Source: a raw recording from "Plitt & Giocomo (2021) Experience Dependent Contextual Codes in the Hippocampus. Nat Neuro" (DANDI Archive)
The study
Head-fixed mice ran virtual linear tracks whose appearance could be blended between two extremes (morph 0 and 1), while CA1 was imaged through an implanted cannula. It asks how prior experience shapes the way CA1 represents position and context. 'Rare morph' mice trained largely on the extremes; 'frequent morph' mice saw all blends equally often.

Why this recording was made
It is one of many sessions; the excerpt was not chosen for its content and may be uneventful. Awake male rare-morph mouse R6 (wild type), CA1 pyramidal cell layer, two-photon imaging of jGCaMP7f in neurons (AAV1-syn), brighter as calcium rises when a neuron fires. Left: fluorescence. Right: same field, rise above each pixel's clip median divided by local noise; active cells are bright spots, fine speckle is noise. 140 frames, 0 to 44.95 s, about 0.32 s apart (5 raw frames averaged, then smoothed over neighbouring frames, so fast events are blurred); rigidly aligned. Scale not recorded. Lap 40 (morph 1) 2.8-24.3 s; lap 41 (morph 1) from 27.8 s to past the end; reward at 16.0 s (348 cm); licking 15.9-16.7 s. Mean speed is near zero at 20-22 s and 2 cm/s at 32-34 s.

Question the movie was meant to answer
Which cells brighten, when, and does their activity relate to track position, running, stopping, reward or the interval between laps?

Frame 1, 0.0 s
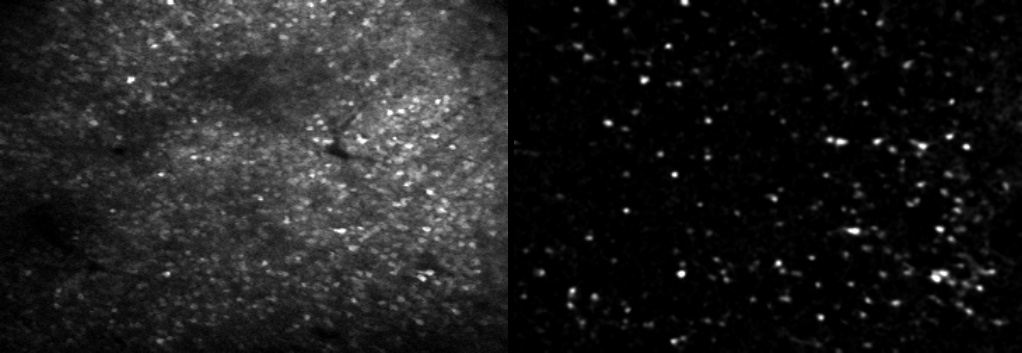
CA1 pyramidal neurons sit here as a densely packed sheet of cell bodies, seen as fine grain interrupted by dark, unlabelled gaps that are probably blood vessels. Each cell combines input from CA3 and entorhinal cortex. When it fires, especially in a burst, calcium enters through voltage-gated channels and jGCaMP7f brightens, then fades over roughly a second or less, so the signal trails the spikes. In other work, many of these cells are place cells, firing at particular track positions during running, while in pauses groups can fire together in sharp-wave ripples. Two laps of the same morph 1 track will test whether cells recur by position or instead follow reward, stopping or the gap between laps.

The mouse is now between laps, 2.8 s before lap 40. Even so, CA1 is not silent: a scattered minority of cells stands above its own clip median, while most of the sheet stays near baseline. Active cells lie among quiet ones, with a few touching pairs, as expected where neighbours need not share a field. More are active in the brighter-labelled part of the sheet, though expression or focal plane could favour detection there. These cells may be finishing earlier activity or firing in the interval itself; one frame cannot say.

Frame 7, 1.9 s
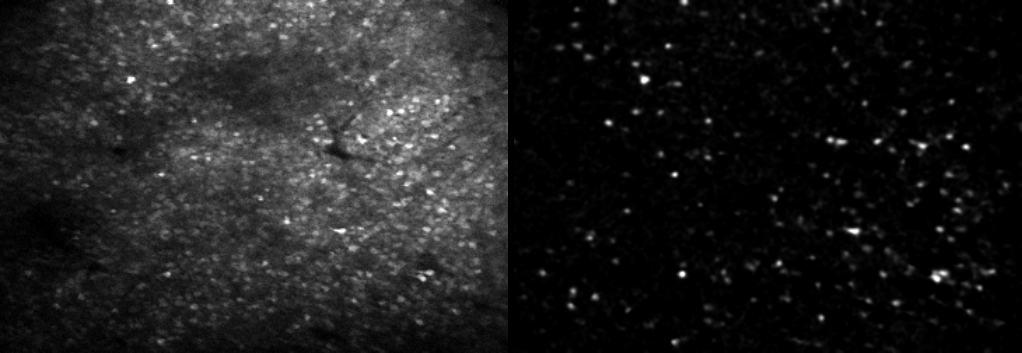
CA1 is already changing its active set during the interval between laps: much of the starting set fades while several cells switch on. About seven in ten of the cells that stood out at the start still do at 1.9 s, but they have typically lost about a quarter of their signal. The loss is uneven: several moderately bright cells in the well-labelled region fade clearly, while a tight cluster and one elongated cell nearby hold most of theirs. Against this, two cells high in the dimmer-labelled part strengthen strongly, one of them from silence at about 1 s, another in the well-labelled region roughly triples, and a few more begin to rise after 1.3 s.

The mouse is running at about 27 cm/s here, so this interval is not rest, and the risers could follow running, the view between laps or the approach to the next one. A single brief jGCaMP7f transient should have largely decayed by now, so the persistent cells are probably still firing at a falling rate or clearing a large calcium load. No synchronous burst, as a large population event might produce, is visible, though averaging could hide a brief one.

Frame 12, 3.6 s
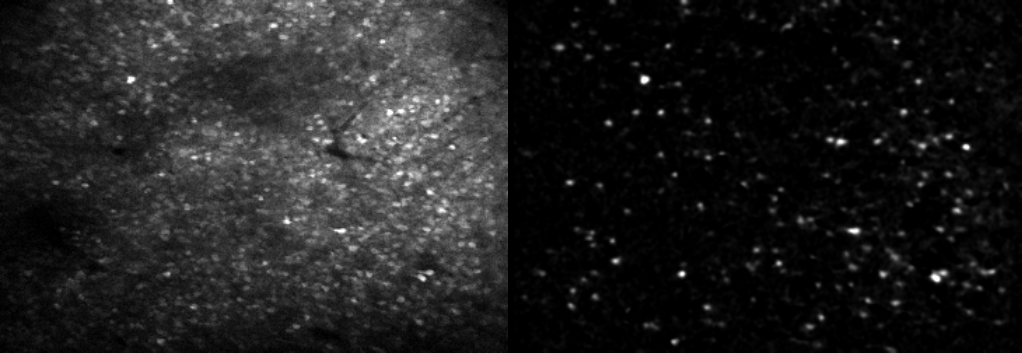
As lap 40 begins at 2.8 s, CA1 recruits a clear set of new cells on top of a population that carries over from the interval, so more cells are active at 3.6 s than at 1.9 s. Many of the newcomers do not wait for the lap: about twenty cells pass the midpoint of their rise between 2.5 and 3.0 s, and several were already climbing by 2.6 s. A later group, including two cells in the upper well-labelled region, starts only at about 3.0-3.3 s and is strong by 3.6 s. Several older cells weaken meanwhile, one in the dimmer-labelled part losing about half its signal. The brightest cell, the elongated cell and the tight cluster persist across the boundary.

The mouse runs through the boundary at about 33 cm/s, so running onset does not explain these cells. The later group probably responds to the start of the track, where place cells can have fields in other work, while the early risers fit the approach to the lap, though smoothing blurs their onsets. Cells that persist on both sides are not tightly tied to the interval itself. Whether the newcomers return near 27.8 s, when lap 41 starts, will test this.

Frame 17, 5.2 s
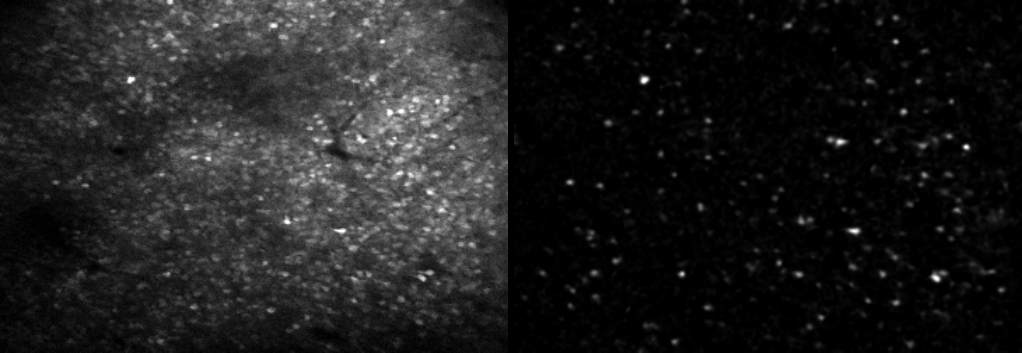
CA1 adds several early-track cells in the first seconds of lap 40 before the overall pattern fades. As the mouse runs from about 23 to 76 cm at 33 cm/s, a cell low in the middle of the sheet climbs from near baseline to strong by 4.9-5.2 s, another high in the well-labelled region appears at about 4.5 s and keeps rising, and one near the edge of that region peaks around 4.2-4.5 s and then weakens, as after a short burst. These staggered rises probably mark place fields near the start of the track, though one pass cannot separate position from time since lap onset.

The number of active cells peaks near 3.9 s and has dropped by about a third at 5.2 s. Several cells in the dimmer-labelled part that stood out at 3.6 s weaken, as place cells would on leaving their fields. The background across the sheet also brightens to about 4.2-4.5 s and then falls, probably diffuse neuropil signal, so the faintest spots here are unreliable.

The brightest cell, the elongated cell and the tight cluster remain, though the last two are weaker. Their slow decline has now spanned the interval and the lap start, so ongoing firing is uncertain; high resting calcium could contribute.

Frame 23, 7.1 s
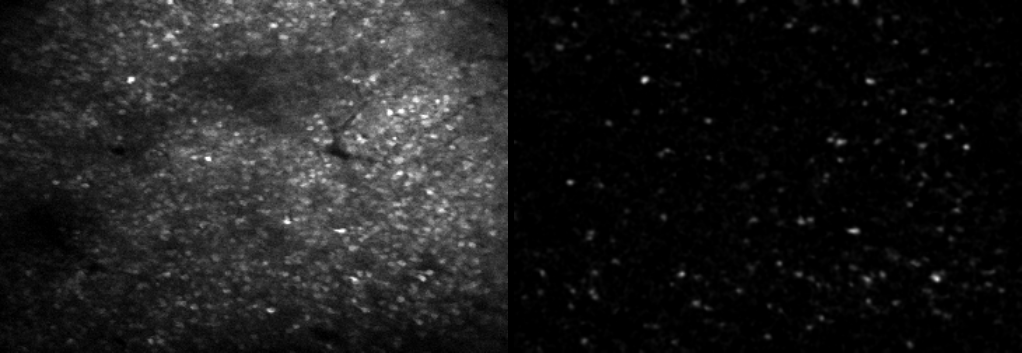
CA1 keeps moving slowly from one active set to another, with no coordinated burst. Most cells that stood out at 5.2 s, including the elongated cell and the tight cluster, dim further, and only about a third of them remain clearly active. The cell near the edge of the well-labelled region also keeps fading, about 3 s after its rise. That is long for one brief jGCaMP7f transient, so it probably kept firing at a falling rate or had a large calcium load to clear.

A few cells go against this decline while the mouse runs at about 33-35 cm/s from 76 to 144 cm. One below the vessel begins a slow rise at about 5.8 s, and another, low in the well-labelled region, emerges around 6.1-6.5 s and holds to 7.1 s. Their staggered onsets suit place cells entering successive fields and make a single shared trigger less likely. They also show that a uniform loss of signal cannot explain everything, although a fall in the diffuse background around 5-6 s contributes to the common fading of weak cells.

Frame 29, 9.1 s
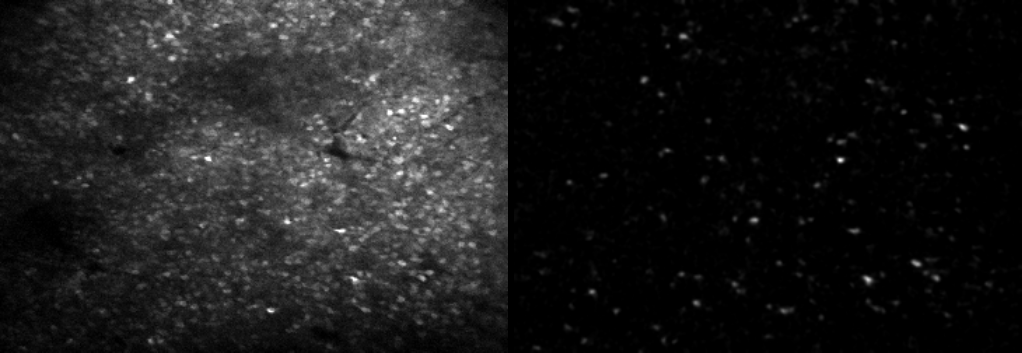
CA1 now shows its clearest handover so far in lap 40: several cells strengthen in turn as others fall silent. Below the vessel, the pyramidal cell that was faint by 7.1 s strengthens through 7.8-8.4 s and stays high at 9.1 s. Near the outer edge of the well-labelled region, a second cell climbs steeply from about 8.1 s, while low in the sheet one cell regains a strong signal. The brightest cell of the tight cluster, still strong at 7.1 s, loses almost half its signal by 7.8 s, just as a close neighbour brightens and holds.

Those opposite changes side by side are hard to explain by focus drift or bleaching, so firing is probably passing between cells. The mouse covers about 144 to 206 cm here at roughly 27-35 cm/s, and staggered onsets lasting a second or more fit place cells with successive, overlapping fields. At steady speed, elapsed time in the lap would fit equally well. The elongated cell keeps dimming, and the risers are scattered and few: the active set is close to its smallest of the clip so far, unlike a population-wide burst.

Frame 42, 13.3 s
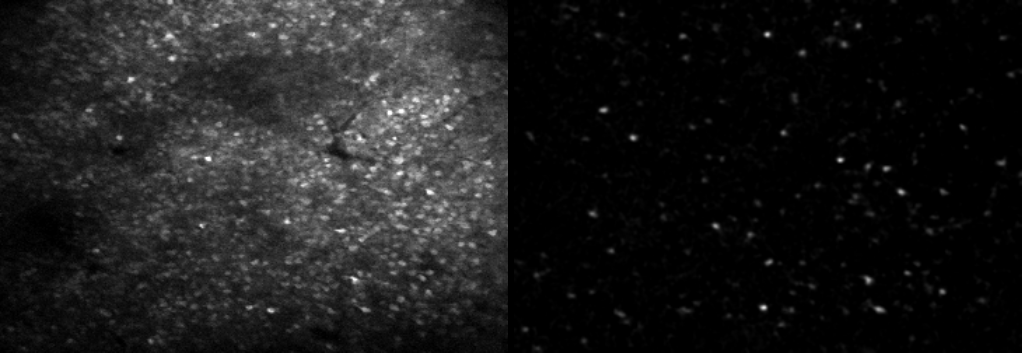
CA1 continues its handover through the middle of lap 40, while the mouse runs from about 206 to 314 cm and slows from about 30 to 16 cm/s after 12 s. Low in the sheet, one cell strengthens to about 10.3-10.7 s, then fades. A nearby elongated cell emerges at 10.3 s, is strongest around 11-12 s and declines in turn, while a third, farther along, builds slowly from about 10.3 s and is bright at 13.3 s. In the dimmer-labelled part of the sheet, one cell rises from about 10.3 s and holds, another starts at about 12.3 s, and others appear only near 13.3 s.

This staggered, overlapping order probably reflects place cells with successive fields, although elapsed time remains possible. All these onsets precede reward at 16.0 s, so delivery cannot have triggered them; the latest could still reflect slowing or the approach to the reward.

The first elongated cell, active since the start of the clip, has returned to its clip median by about 12.6 s yet stays bright in raw fluorescence, so high resting calcium or strong expression explains much of its brightness, rather than continuous firing.

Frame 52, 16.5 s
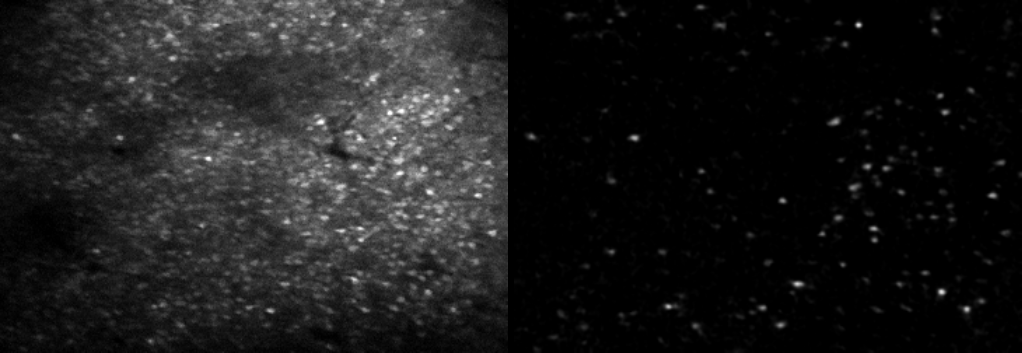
CA1 recruits a close group of cells as the mouse slows before reward, then a smaller one around delivery at 16.0 s, with no population-wide burst. About sixteen cells pass the midpoint of their rise between 13.5 and 14.0 s, near 317-325 cm, more than in any half second since the lap began; others follow singly to 15.8 s. Speed falls from about 16 to 9 cm/s here, so the group could mark position, slowing or anticipation of reward, but not delivery. In the centre of the well-labelled region, one cell rises from 13.9 s and eases after 15.2 s, while the cell touching it brightens from about 15.8 s. The low cell that was bright at 13.3 s fades slowly.

A further cell in the lower well-labelled region is already climbing at 15.2-15.5 s and strong by 16.5 s, so its rise cannot be a response to delivery; it probably reflects position near 348 cm or reward anticipation. The central newcomer and a few others brighten mainly after 15.8 s, overlapping with licking and reward. In other work, some CA1 cells keep fields fixed relative to reward (PMC12229899), but position, slowing and licking remain possible causes here, and frame smoothing blurs the order.

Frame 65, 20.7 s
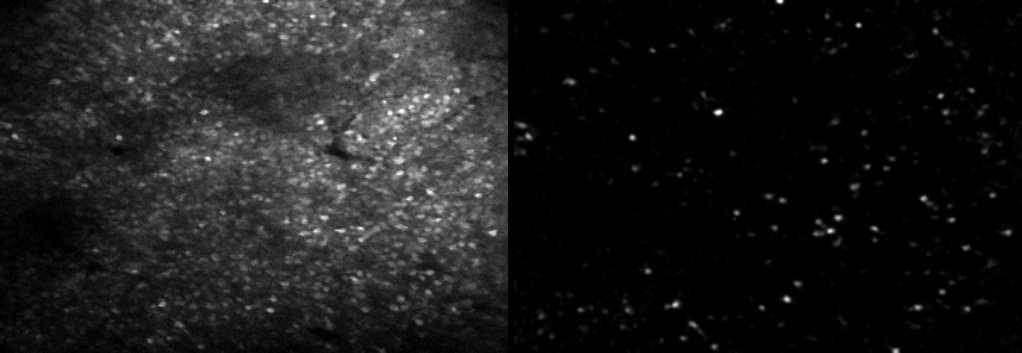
CA1 first sustains its activity after reward, then changes its active set as the mouse arrives at a near stop. A cell in the centre of the well-labelled region strengthens from 16.5 to about 18.4 s and stays high to 19.4 s, outlasting licking by over 2 s. A bright low cell also holds to about 18 s, then fades. Reward or the track beyond 348 cm could each drive these responses.

The mouse then runs from about 363 to 431 cm between 18 and 20 s and halts. By 20.7 s, many neighbours of the sustained cells have weakened. Several adjacent cells in the well-labelled region, faint or silent at 20.0 s, brighten together, along with one farther out. In the dimmer-labelled part, one cell goes from near baseline to among the brightest, and weak signals appear lower in the sheet.

This closer timing coincides with near-zero speed, so a rest-related event, perhaps including ripples, is possible but unproven. Because the mouse has only just reached this place, cells with fields there would also fire, and in other head-fixed mice CA1 cells go on encoding location while the animal is immobile (PMC13400744). The vessel keeps its outline as the diffuse background dims, so a focus shift is an unlikely cause.

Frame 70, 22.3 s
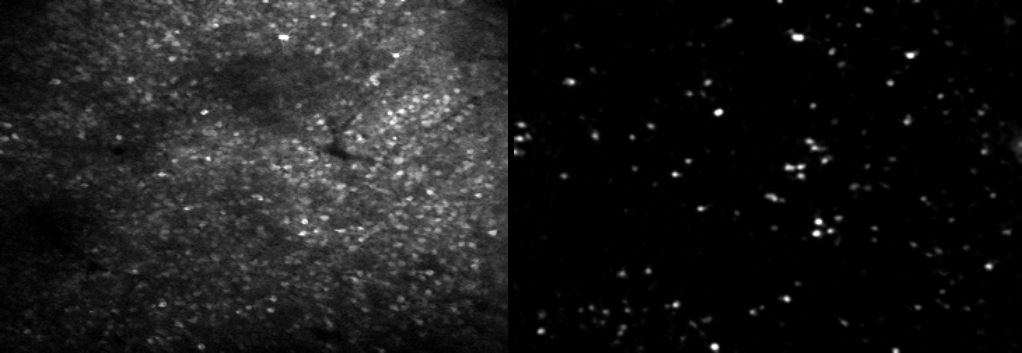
CA1 recruits more cells while the mouse is almost still at about 431 cm, so advancing through place fields cannot explain this turnover. One cell high in the well-labelled region rises from 21.0 s and is strong by 21.7 s. Beside the vessel, several touching or neighbouring cells build together from about 21.3 s. Above them, a cell barely visible at 21.3 s is among the brightest by 22.0 s, in raw fluorescence too. Meanwhile, some cells farther out in the well-labelled region fade. About thirty cells pass the midpoint of their rise between 21 and 22 s, the densest recruitment since the lap began.

These staggered onsets span about a second, and the isolated cell that lit up by 20.7 s stays bright throughout. One sharp-wave ripple, lasting roughly a tenth of a second in other work, would not produce this alone; several ripples, or continued firing tied to the stopping place or immobility, could. In other mice, a subset of place cells fires more when arousal rises during immobility (PMC13400744). The latest risers might instead reflect preparation to run again. The diffuse background is at its lowest while these cells brighten and the vessel keeps its outline, so a general gain in signal or a focus shift is unlikely.

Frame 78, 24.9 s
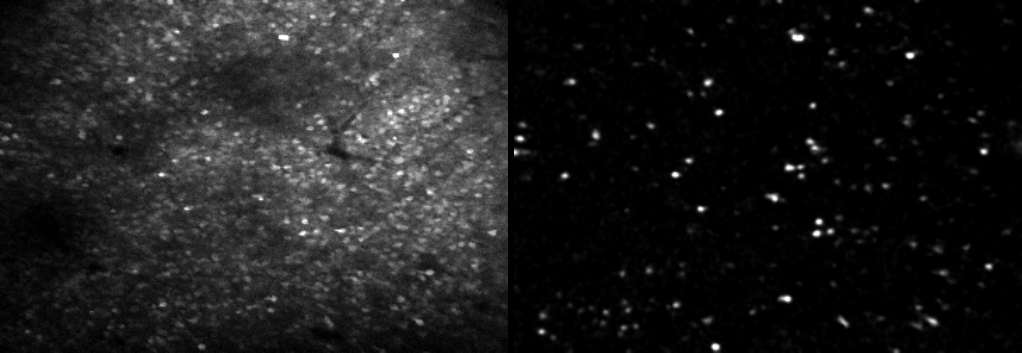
CA1 largely keeps the set of cells recruited around the stop, even as lap 40 ends at 24.3 s. The vessel-side group and the bright cell high in the sheet persist past that boundary, so their activity is not confined to near-zero speed, although slow calcium clearance could prolong it.

Turnover is limited and staggered. At the outer edge of the well-labelled region, one cell strengthens from 22.3 to 23.0 s and stays high to 24.9 s, while another near it peaks at about 23.3 s and then weakens. A few cells elsewhere strengthen by 23.3 s. The mouse has begun to move again, from 431 to 447 cm by 24 s, so these risers probably reflect resumed movement or the final stretch of track.

One elongated cell low in the sheet, silent until about 23.6 s, emerges at 23.9 s and is strong by 24.9 s; in raw fluorescence it is a cell body with a short process. It therefore switches on across the lap's end and is the clearest candidate for a cell tied to the interval or renewed running. Weak speckle spreads at the same time because the diffuse background brightens as running resumes, probably neuropil activity, so only the faintest spots are doubtful.

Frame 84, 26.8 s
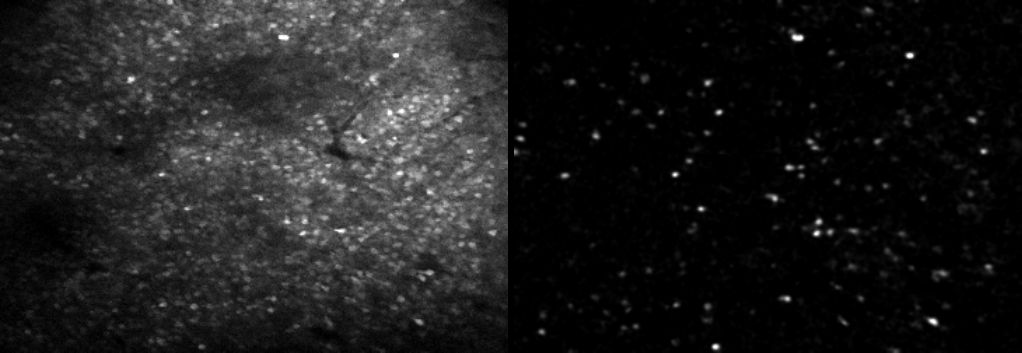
CA1 lets its stop-related set fade during the interval between laps while an interval set takes over, much of it the same cells as before lap 40. The touching cells beside the vessel and the cluster below them dim together from 24.9 to 26.8 s but remain visible, while two very bright cells high in the sheet hold better. This decline outlasts one brief jGCaMP7f transient, so these cells probably keep firing at a falling rate or are clearing a large calcium load.

The elongated cell that emerged around the lap's end climbs to a plateau by about 25.2 s and stays there, although it was silent in the first interval. Others do repeat: two cells high and low in the dimmer-labelled part, the brightest cell of the opening interval, and several in the lower well-labelled region rise again. Of 49 cells rising between 25.0 and 27.6 s, 27 also rose in the two seconds or so before lap 40, against about five expected by chance, and the closest match comes at a similar time before lap start.

CA1 therefore has a repeatable pattern for the interval or approach to a lap. The mouse runs at about 30 cm/s in both, so running could contribute, but running alone would not select the same cells.

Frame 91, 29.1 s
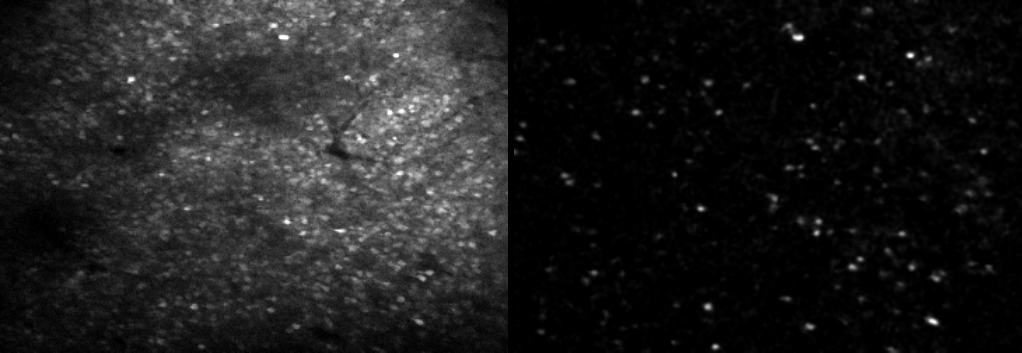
As lap 41 begins at 27.8 s, CA1 recruits many of the cells that it recruited at the start of lap 40, on top of the fading stop-related set. Of 59 cells rising between 26.8 and 29.1 s, 36 also rose around the start of lap 40, against about ten expected by chance. They include a cell low in the dimmer-labelled part that is rising before the lap begins and peaks near 28.1 s, a low central one that builds through 28.8 s, and several low in the well-labelled region that are clear by 28.5 s. Recurrence within a second or so of the same event points to cells tied to the approach and first stretch of track, though position and elapsed time still run together here.

Not every newcomer repeats. The clearest one, above the vessel, is silent at 27.5 s, faint at 27.8 s and strong by 28.5 s, yet was silent at the start of lap 40, so it follows something that differs between laps. The touching cells beside the vessel keep fading, while the two very bright cells high in the sheet and the elongated cell low in the sheet persist. The diffuse background peaks at 28.8-29.1 s during fast running, about 40 cm/s, which makes the faintest risers unreliable.

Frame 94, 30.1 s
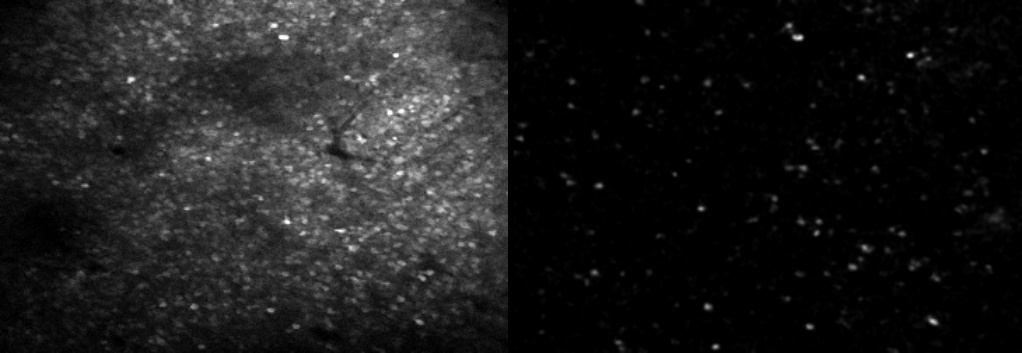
CA1 mostly fades over this second of lap 41, with a few early-track cells joining, much as in the first seconds of lap 40. The start-of-lap cell above the vessel dims steadily from 29.1 s but is still clear at 30.1 s, which fits firing that has slowed or stopped as the mouse leaves the track's start.

Against this decline, one cell in the lower well-labelled region builds from about 29.4 s and is clear by 29.8-30.1 s, in raw fluorescence too. Another in the dimmer-labelled part strengthens over the same period, and a low central cell just emerges. All three were active near 3.5-5 s in lap 40, the last reaching full strength by 5.2 s. The mouse is now at about 45-80 cm, and the rising cells match those at about 45-55 cm in lap 40 best. They are probably early-track place cells, though the mouse ran at similar speed in both laps, so elapsed time fits equally well.

The two very bright cells high in the sheet persist, so they are not tied to the start. The speckle recedes as the mouse slows from its fastest running, as a diffuse neuropil signal would, and the broad patch at the outer edge also looks more like neuropil than one cell firing.

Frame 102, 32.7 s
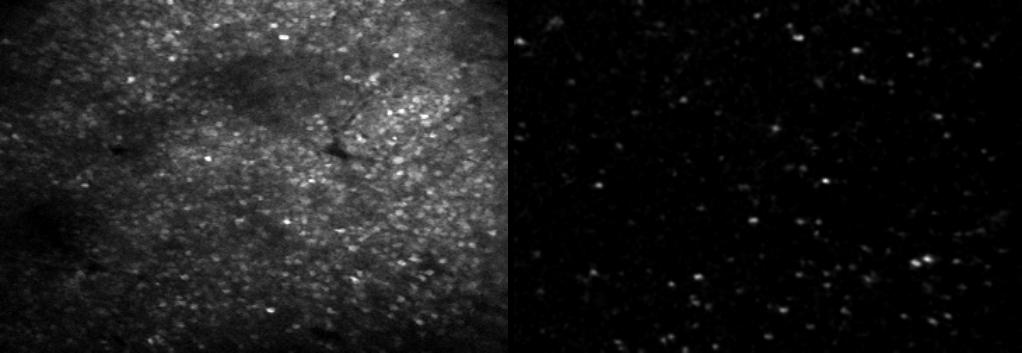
CA1 replaces its early-lap cells with a new, staggered set as the mouse runs from about 82 to 149 cm, at about 28 cm/s until 32 s, and then enters a slow stretch (mean 2 cm/s at 32-34 s). The lower well-labelled cell active at 30.1 s fades steadily, while two close neighbours farther out build from about 30.4-31.0 s and are strongest by 32.0-32.7 s. Below the vessel, an isolated cell goes from near silent at 30.4 s to strong by 31.7 s, clear in raw fluorescence too. The dimmer-labelled cell noted earlier peaks near 31.4 s and declines. A cell near the centre builds steadily from 30.7 s.

These onsets precede 32 s, so slowness did not trigger them. They probably mark place fields: 51 of 83 rising cells also rose over the same stretch of lap 40, against about 14 expected. One of the two outer neighbours is among the repeaters, while its partner and the central cell barely responded there, so the sequence is similar rather than identical. Position and elapsed time still coincide, because both laps were run alike to this point. No population-wide burst appears. Of the two persistent cells high in the sheet, one holds better than the other, so they are not a single unit.

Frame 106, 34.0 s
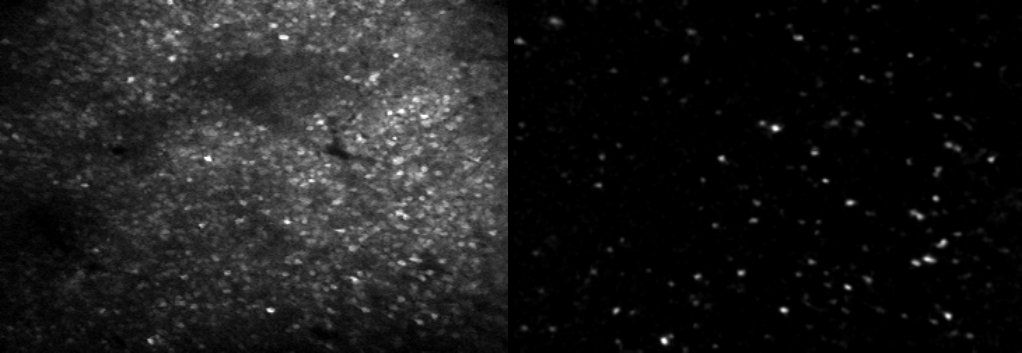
CA1 shifts from handing activity between cells to recruiting about two dozen within a second, as the mouse slows almost to a halt. Around 33.3 s, several scattered cells in the well-labelled region, including neighbouring pairs, emerge from near baseline and are still climbing at 34.0 s. One isolated cell below the vessel and one low in the dimmer-labelled part rise over the same period, and the cell near the centre keeps strengthening. Meanwhile the earlier cell below the vessel fades, and the two outer neighbours remain bright.

Mean speed is about 2 cm/s over 32-34 s, while the listed position is 141 cm at 32 s and 164 cm at 34 s, so the exact moment of the halt is uncertain, but little track is covered. Entry into this many separate place fields is therefore an unlikely full explanation, and the match to the same stretch of lap 40, strong until now, becomes weak. Activity tied to low speed, possibly including ripples, fits better, though smoothing cannot resolve those, and preparation to run again is another possibility. These are mostly not the cells recruited at the lap 40 stop, so no common set of stopping cells appears; stops at different places engage different cells. The vessel keeps its outline, so a focus shift is unlikely to create these risers.

